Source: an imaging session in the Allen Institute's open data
# Two gratings make a ring: the visual cortex of a mouse that fidgets, runs and gives up

A mouse was shown the same two pictures of vertical bars about 2,400 times. Its primary visual cortex (V1) answered with a continuous family of activity patterns, arranged in a closed ring. The population jumped around this ring when the animal moved and crept along it when the animal sat still. Two pictures of horizontal bars, shown just as often, gave two fixed patterns.

The likeliest explanation is that the eyes were moving sideways, and that these neurons report where the bars fall on the retina. Movement also changed the circuit's own dynamics. In the still mouse, the population reached its highest activity a third of a second after each picture had gone. In the running mouse that peak all but vanished.

## The circuit and the experiment

V1 receives the retinal image through the thalamus, mainly in layer 4, and passes it up to layers 2 and 3. Many of its neurons prefer bars of one orientation. The classical "simple cells" also care about phase, meaning exactly where the light and dark bars lie.

This session followed 2,823 neurons for an hour in a 100-day-old female mouse. They lay in eight planes, 38 to 328 µm deep, within one column of V1 400 µm wide. A fast calcium indicator, jGCaMP8s, was targeted to the cell bodies of excitatory and inhibitory neurons alike, so the two classes cannot be told apart. Each plane was sampled 9.5 times a second. Finer timings come from pooling flashes and, judging by stray light from the screen, run about 20 ms early. Activity is given as a percentage of a cell's baseline fluorescence.

The mouse was head-fixed on a wheel, at an early stage of learning to detect changes. A stationary grating flashed for 250 ms every 750 ms, 4,797 times in all. On 296 flashes it turned by 90 degrees, and a prompt lick could earn water.

Each orientation came in two versions, one rotated half a turn from the other. The neurons treated these as a grating and its reverse, with light and dark bars exchanged, and I call them that. Which pair was vertical is assumed from the usual convention for grating angles. Below, "running" means faster than 5 cm/s over two successive flashes and "still" means slower than 0.5 cm/s, both without licking.

## 1. The code for vertical bars slides around a ring

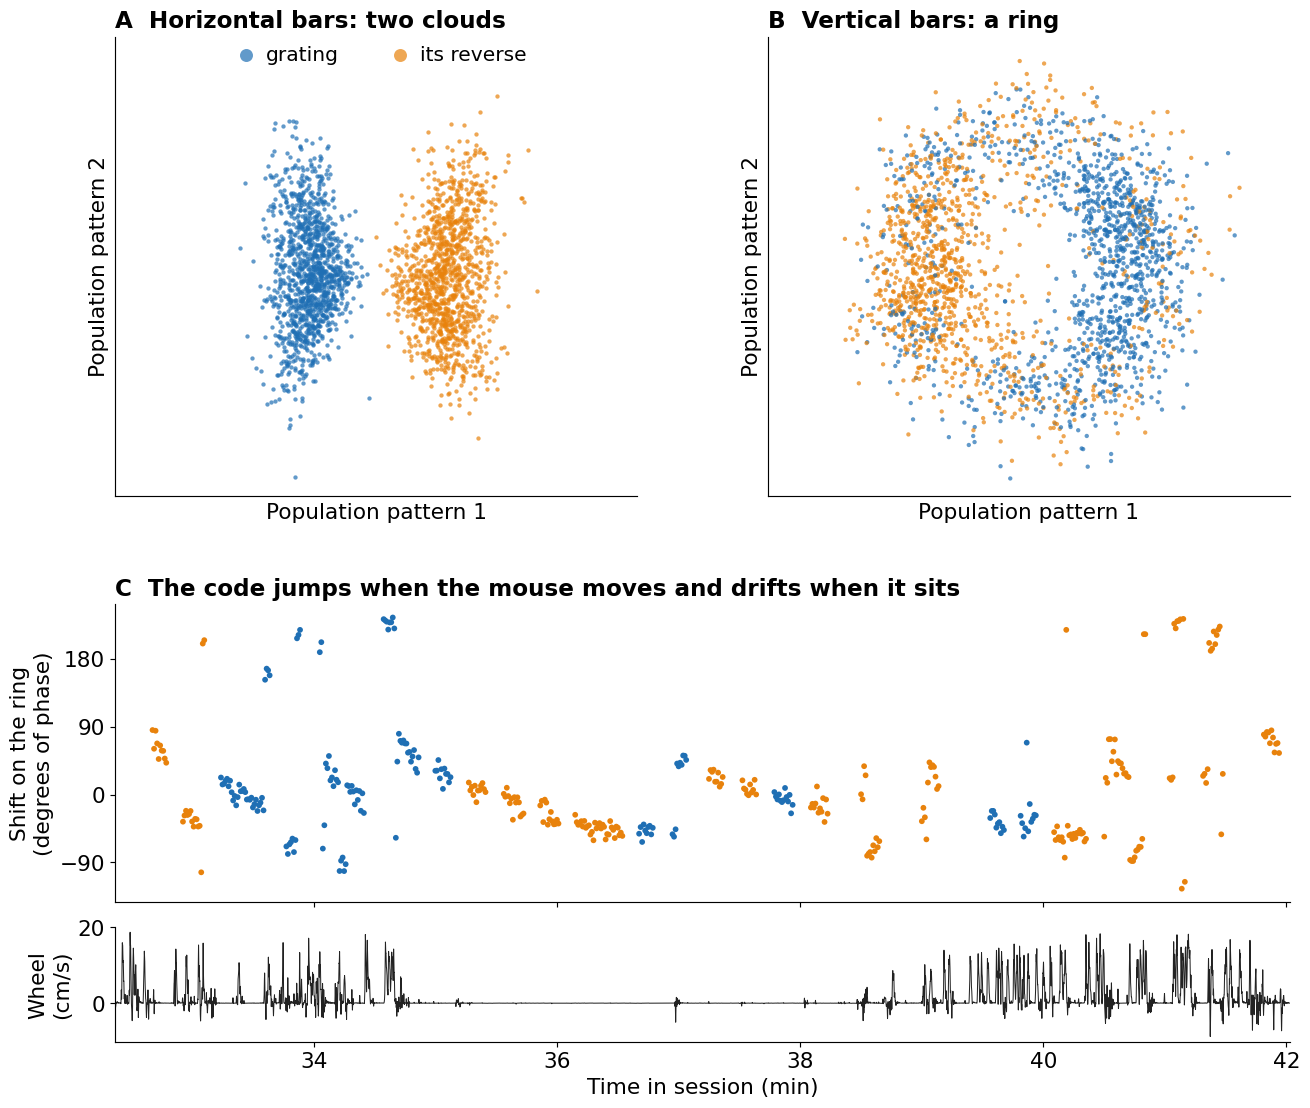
*Each dot is one flash. A and B show the two strongest patterns of variation among 191 cells preferring horizontal bars and 244 preferring vertical bars. C shows how far each vertical flash lay from that grating's usual resting place on the ring.*

The ring emerges once overall response strength is set aside, and it reflects one quantity shared across the column. Two separate sets of about 120 cells, in alternating planes, agreed on the position of a single flash to within a median of 10 degrees of the ring's 360. Mismatched flashes of the same picture differed by 70 degrees. With the mouse at rest, a grating and its reverse landed on opposite sides, 176 degrees apart. Position on the ring therefore behaves like phase, with half a turn equal to the width of one bar.

That position changed while the picture did not. It jumped by more than 60 degrees between 177 of 1,281 pairs of successive flashes when the wheel was moving, even slightly. It did so between only 2 of 973 pairs when the wheel was at rest. During rest it drifted by about 2.5 degrees a second, in the same direction in 84% of 89 stretches, slowing to about 1 degree a second in long rests.

The shifts were large enough to invert the code. A linear readout trained on the still mouse told the two vertical gratings apart on 94% of new still flashes. During running it scored 27%, well below chance. For the horizontal pair it scored 100% in both states. The inversion belonged to the first twelve minutes, when the mouse ran hardest, rather than to running as such. Vertical bars then scored 13% during running and 34% even in the few still moments, against 56% in later runs.

Other work shows that head-fixed mice make rapid, mainly horizontal eye movements, averaging about 12 degrees of visual angle, when they try to turn their heads (Meyer and colleagues, 2020, PMC7284311). A sideways eye movement carries vertical bars across a cell's receptive field but slides horizontal bars along their own length. That would explain the ring, the jumps and the immunity of horizontal bars together. Movement of the brain under the microscope should have disturbed both orientations. No eye measurements were available, however, so gaze remains an inference.

## 2. The ring is made of simple cells, and their "noise" is partly signal

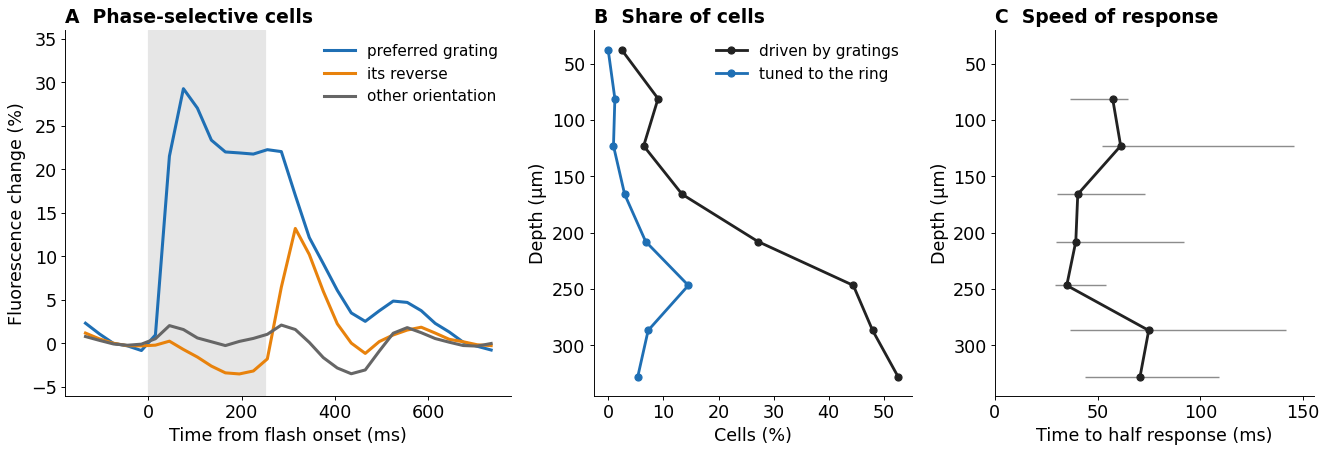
*A: mean activity of 224 cells with fast responses to horizontal bars, on flashes not used to choose them. Grey marks the flash. B: share of cells at each depth. C: median and middle half of response times among orientation-selective cells.*

Horizontal bars reveal the building block, because their phase held steady. Among 224 cells with a fast response to them, 91% responded at least three times more to one version than to the other. The median cell brightened by 19% at the onset of its preferred grating and not at all at the onset of the reverse. But 59% fired when the reverse grating disappeared, against 2% when the preferred one did.

This is how a simple cell should behave. Removing a dark bar brightens that patch of retina, just as adding a light bar does. The textbook mechanism is excitation from one contrast paired with inhibition from the other, though calcium signals cannot show those inputs directly.

Among cells preferring vertical bars, 173 were clearly tuned to position on the ring, and their preferences covered the whole circle. Of these, 77% also fired at the end of flashes on the opposite side of the ring. Ring position, read from cells in other planes, explained a median 26% of their flash-to-flash variance. Which vertical picture was on the screen explained 3%. Across vertical-preferring cells generally, the figures were 12% and 1%.

The tuned cells therefore look unreliable to anyone who knows only the screen. Across repeats of one picture, cells with similar phase preferences fluctuated together (correlation 0.31), and cells with opposite preferences fluctuated against each other (−0.19). With ring position accounted for, the values fell to about 0.1 and zero. Much of their apparent shared noise was probably a faithful report of a shifting retinal image.

## 3. The fastest cells concentrate near one depth

Gratings drove 31% of all cells, counting a reliable rise of at least 5% during the flash. The share climbed from 10% at 81–166 µm to 48% at 247–328 µm. A rise with depth is known (O'Herron and colleagues, 2020, PMC7092962). It was steep here, although just two orientations will miss many cells with other preferences.

The plane at 247 µm stood out. Ring-tuned cells made up 15% of it, against 7% in the planes 40 µm above and below. Its orientation-selective cells reached half their response at least 40 ms sooner, in the median, than those at 287 µm, a mixture of fast and slow cells. They also led the cells at 123 µm, which were scanned at the same instant, by 26 ms, but those at 208 µm by only 5 ms. Fast cells for horizontal bars were about as common in the deepest plane (12%) as at 247 µm (15%).

My guess is that this plane cuts through cells with strong direct input from the thalamus, near the top of layer 4. The depth is shallow for that layer, and no anatomical marker confirms it.

## 4. The resting cortex answers each flash three times

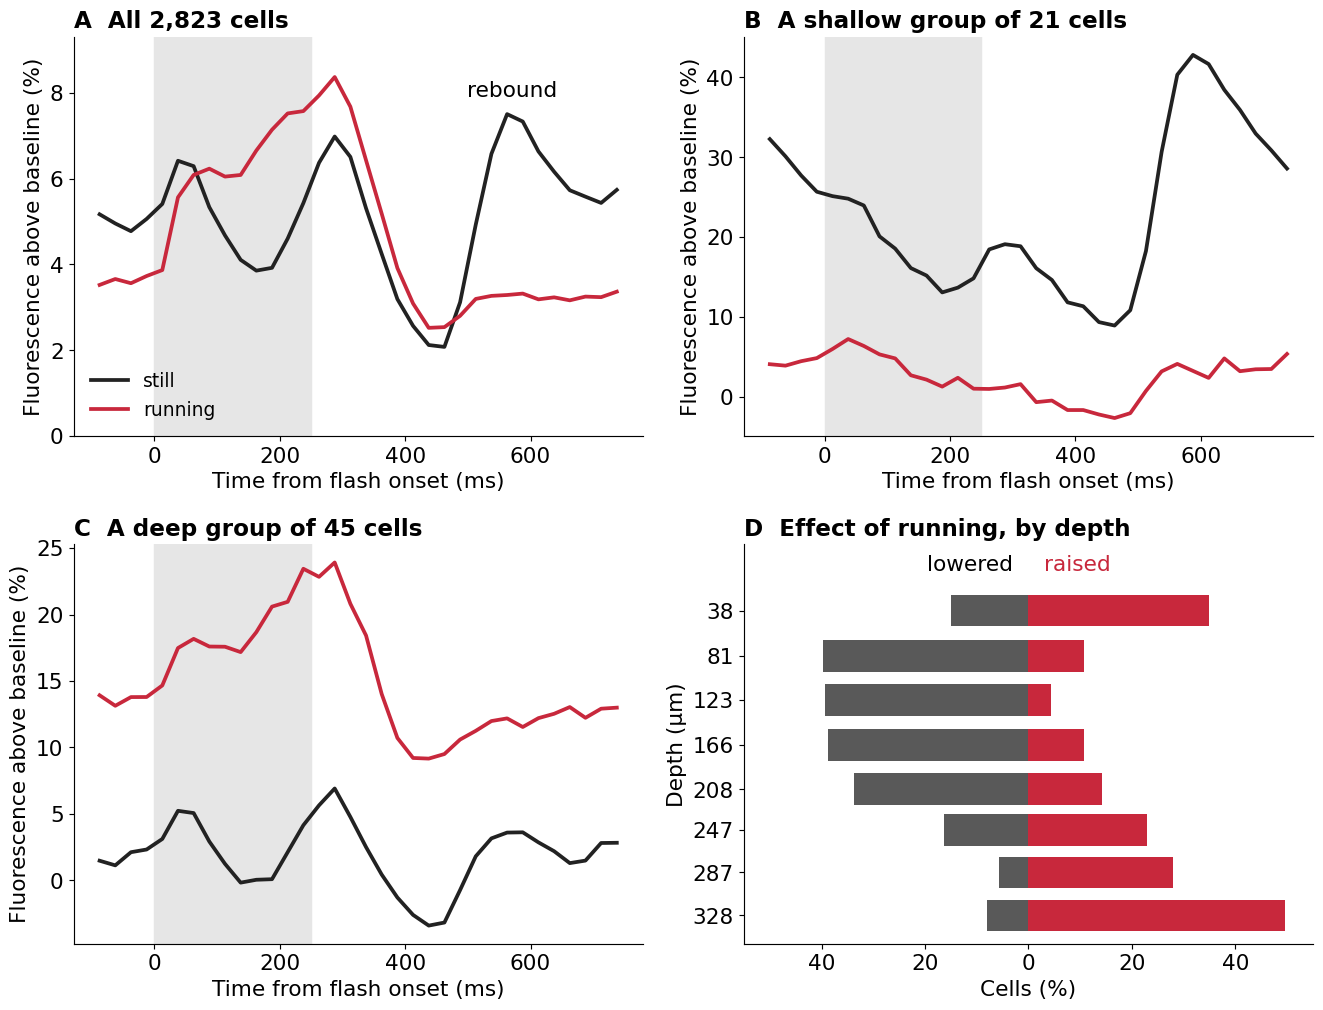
*A–C: mean activity around repeated flashes in the still and the running mouse. D: share of cells whose overall activity running reliably lowered or raised, relative to still periods close in time.*

In the still mouse, population activity peaked about 40, 300 and 560 ms after flash onset. The first peak follows the grating's appearance. The second starts to build while the grating is still on and crests just after it goes. The third coincides with no event on the screen. It rose out of a deep trough at about 450 ms and was the highest of the three.

This rebound lifted the average cell from the trough by 4.5% at rest and by 0.5% during running, when only the deepest plane kept a clear one. The contrast held between flashes close together in time (4.5% against 0.9%), so slow changes over the hour do not explain it. At 90 onsets of movement, the rebound fell from 4.1% to 0.8% within a single flash.

Twelve percent of cells had large rebounds, with a median of 14%, and running at least halved the rebound in 89% of them. Their cell bodies brightened nearly four times more than the surrounding tissue, which argues against stray background light. Across all cells, the size of the rebound was unrelated to the size of the response to the grating (correlation 0.02).

The three peaks are spaced at about 4 Hz. Mouse V1 is known to ring at 3–5 Hz after visual stimuli, and familiar stimuli evoke a similar rhythm that is stronger during immobility, though it persists in movement (Gao and colleagues, 2021, PMC8018737). A 250 ms flash supplies two pushes at just that spacing, so the third peak may be the circuit's next free swing. Release from inhibition in the loop between thalamus and cortex is a plausible source. With only one flash duration, a rhythm cannot be separated from a delayed response to the flash's end.

The rebound was not simply a sign of lost interest. It was at least as large in still moments while the mouse was working (5.8%) as after it had quit (4.2%).

## 5. Running shifts activity from the upper cells to the deep ones

Running strengthened visual responses, as is well known. In 323 cells preferring horizontal bars, which escape the phase shifts, the difference between preferred and non-preferred orientations grew 1.7-fold. It grew in 70% of those cells.

Overall activity behaved differently, and the direction depended on depth. At 81–166 µm, running reliably lowered activity in 39% of cells and raised it in 8%. At 287–328 µm the proportions were reversed, with 7% lowered and 37% raised. Chance would give about 3% for both directions combined. The 40 cells nearest the surface, presumably layer 1 interneurons, were ambiguous: 14 brightened and 6 dimmed, but their firing, estimated from fast calcium transients, did not follow.

Elsewhere the gradient held in estimated firing, which makes dimming by blood vessels an unlikely sole cause. Its balance changed as a run went on. In the first three seconds, firing doubled in the deep cells and rose by a fifth even in the upper ones. Beyond 15 seconds, in ten long and generally faster bouts, upper firing had halved and most of the deep excitation had faded.

The upper cells lost activity mostly between flashes. Running lowered estimated firing in 37% of them during the grey interval but in only 7% during the grating, and cells with large rebounds accounted for most of the loss. Between flashes, 27% of deep cells lost firing too. Running thus seems to remove the rebound from most of the column while amplifying visual drive, of which the deep cells have more. It is known to recruit several classes of inhibitory neuron in V1 (Pakan and colleagues, 2016, PMC5030095), which could supply the suppression. This session cannot separate running from the arousal that accompanies it.

## 6. Small, scattered groups of cells act together

At rest, nearly the whole column rose and fell together from flash to flash, with 97% of cells following the strongest shared fluctuation in the same direction. During repeats of a horizontal grating, these fast fluctuations gave an average correlation between cells in different planes of 0.09 at rest and 0.02 during running. Slower swings stayed shared in both states.

Against this weak background, a few groups were tightly bound. Found in one half of the recording, they kept correlations of 0.4 to 0.7 in the other half, against 0.1 or less for random cells at the same depths. Their members were typically 160 to 210 µm apart, so they were not neighbours sharing light. Some groups were simply ring-tuned cells with similar preferences. Three others followed the animal's state.

The first was 21 shallow cells, 15 of them in the planes at 81 and 123 µm, with a mutual correlation of 0.58. Gratings drove only one of them. Yet at rest they produced a rebound of 28%, six times the population average, and running nearly silenced them. The rebound thus has a small, strongly coupled following near the top of layer 2.

The second was 45 deep cells, 32 of them at 328 µm, with a correlation of 0.57. They sat near baseline at rest and stayed about 15% above it during running, including between flashes. The third was 14 cells across the middle and deep planes that all responded to gratings, on average nearly three times more strongly during running. Allowing for wheel movement lowered the correlations within both groups to about 0.4.

The remaining coupling could come from shared neuromodulatory input or from electrical synapses within a class of interneuron. The third group resembles somatostatin interneurons, whose responses to large stimuli grow with running (Dipoppa and colleagues, 2018, PMC5946730). These identities are guesses.

## 7. The cortex kept reporting changes after the mouse stopped

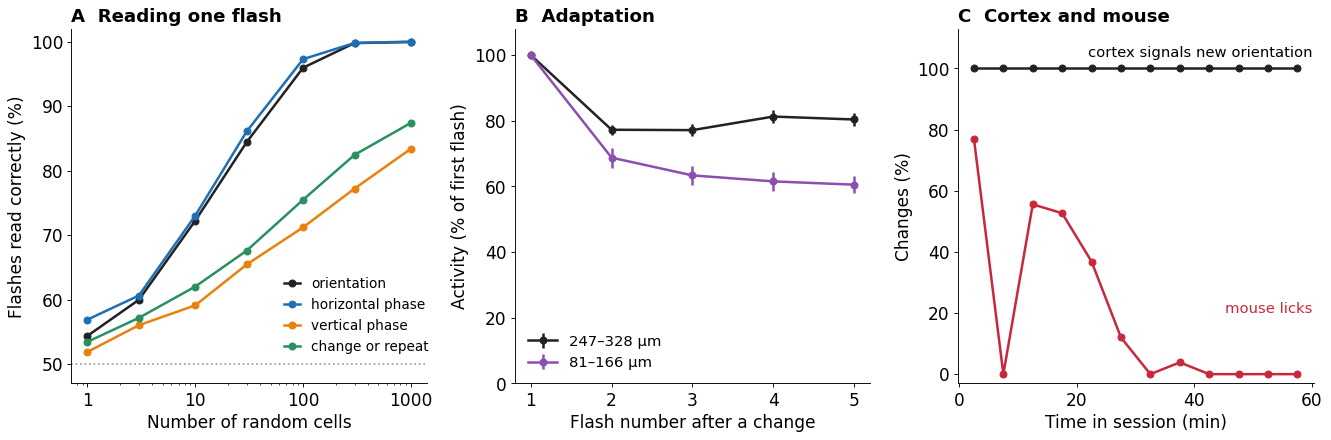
*A: accuracy of a linear readout on stretches of the session it was not trained on; chance is 50%. B: activity of orientation-selective cells during their preferred grating. C: share of changes on which the whole population gave the new orientation, and on which the mouse licked.*

The orientation of a single flash could be read from 10 random cells 72% of the time. Thirty cells gave 84%, 100 gave 96% and 300 gave 99.8%. Thirty cells did better during running than at rest, 88% against 79%, as expected from stronger responses and weaker shared fluctuations. Running itself was about as easy to read, at 87% from 30 cells. Vertical phase reached only 83% even with 1,000 cells, as expected if gaze shifts mislead all cells at once.

A change of orientation raised population activity during the flash by 57% over the flash before, and the whole population told changes from repeats 90% of the time. Most of the extra response was gone by the second flash. By the fifth, selective cells at 247–328 µm kept 80% of their first-flash activity, while those at 81–166 µm kept 61%. Estimated firing fell further, to 58% and 34%. Adaptation that accumulates from one cortical stage to the next would produce this pattern, making the upper layers more specialised for change.

The mouse used this information only intermittently. In the first 24 minutes it answered 34 of 52 changes that came while it was slow or still, compared with licks on 17% of comparable unchanged flashes. It answered only 3 of 33 during running above 10 cm/s, although most of these fell in one six-minute lapse when it missed changes at any speed. After 24 minutes it answered 4 of 186 and ignored most free rewards, as if no longer thirsty.

The population nevertheless gave the correct new orientation on virtually all 230 missed changes. The extra activity at a change was twice as large on the 41 hits as on misses, but that difference halved and was no longer reliable once time in the session, movement and the number of preceding repeats were taken into account. The misses probably arose beyond the coding of orientation in V1.

## What this column does

In this one mouse on one day, the column carried three things at once. It signalled orientation, almost without error at the level of the whole population. It signalled the position of the bars, apparently in retinal coordinates and uncorrected for gaze. And it signalled the animal's state, through a resting rebound, a depth-dependent shift in activity and a few tightly coupled groups. Only the first was needed to earn water. Whether the rebound and the groups grow with training cannot be told from a single session.

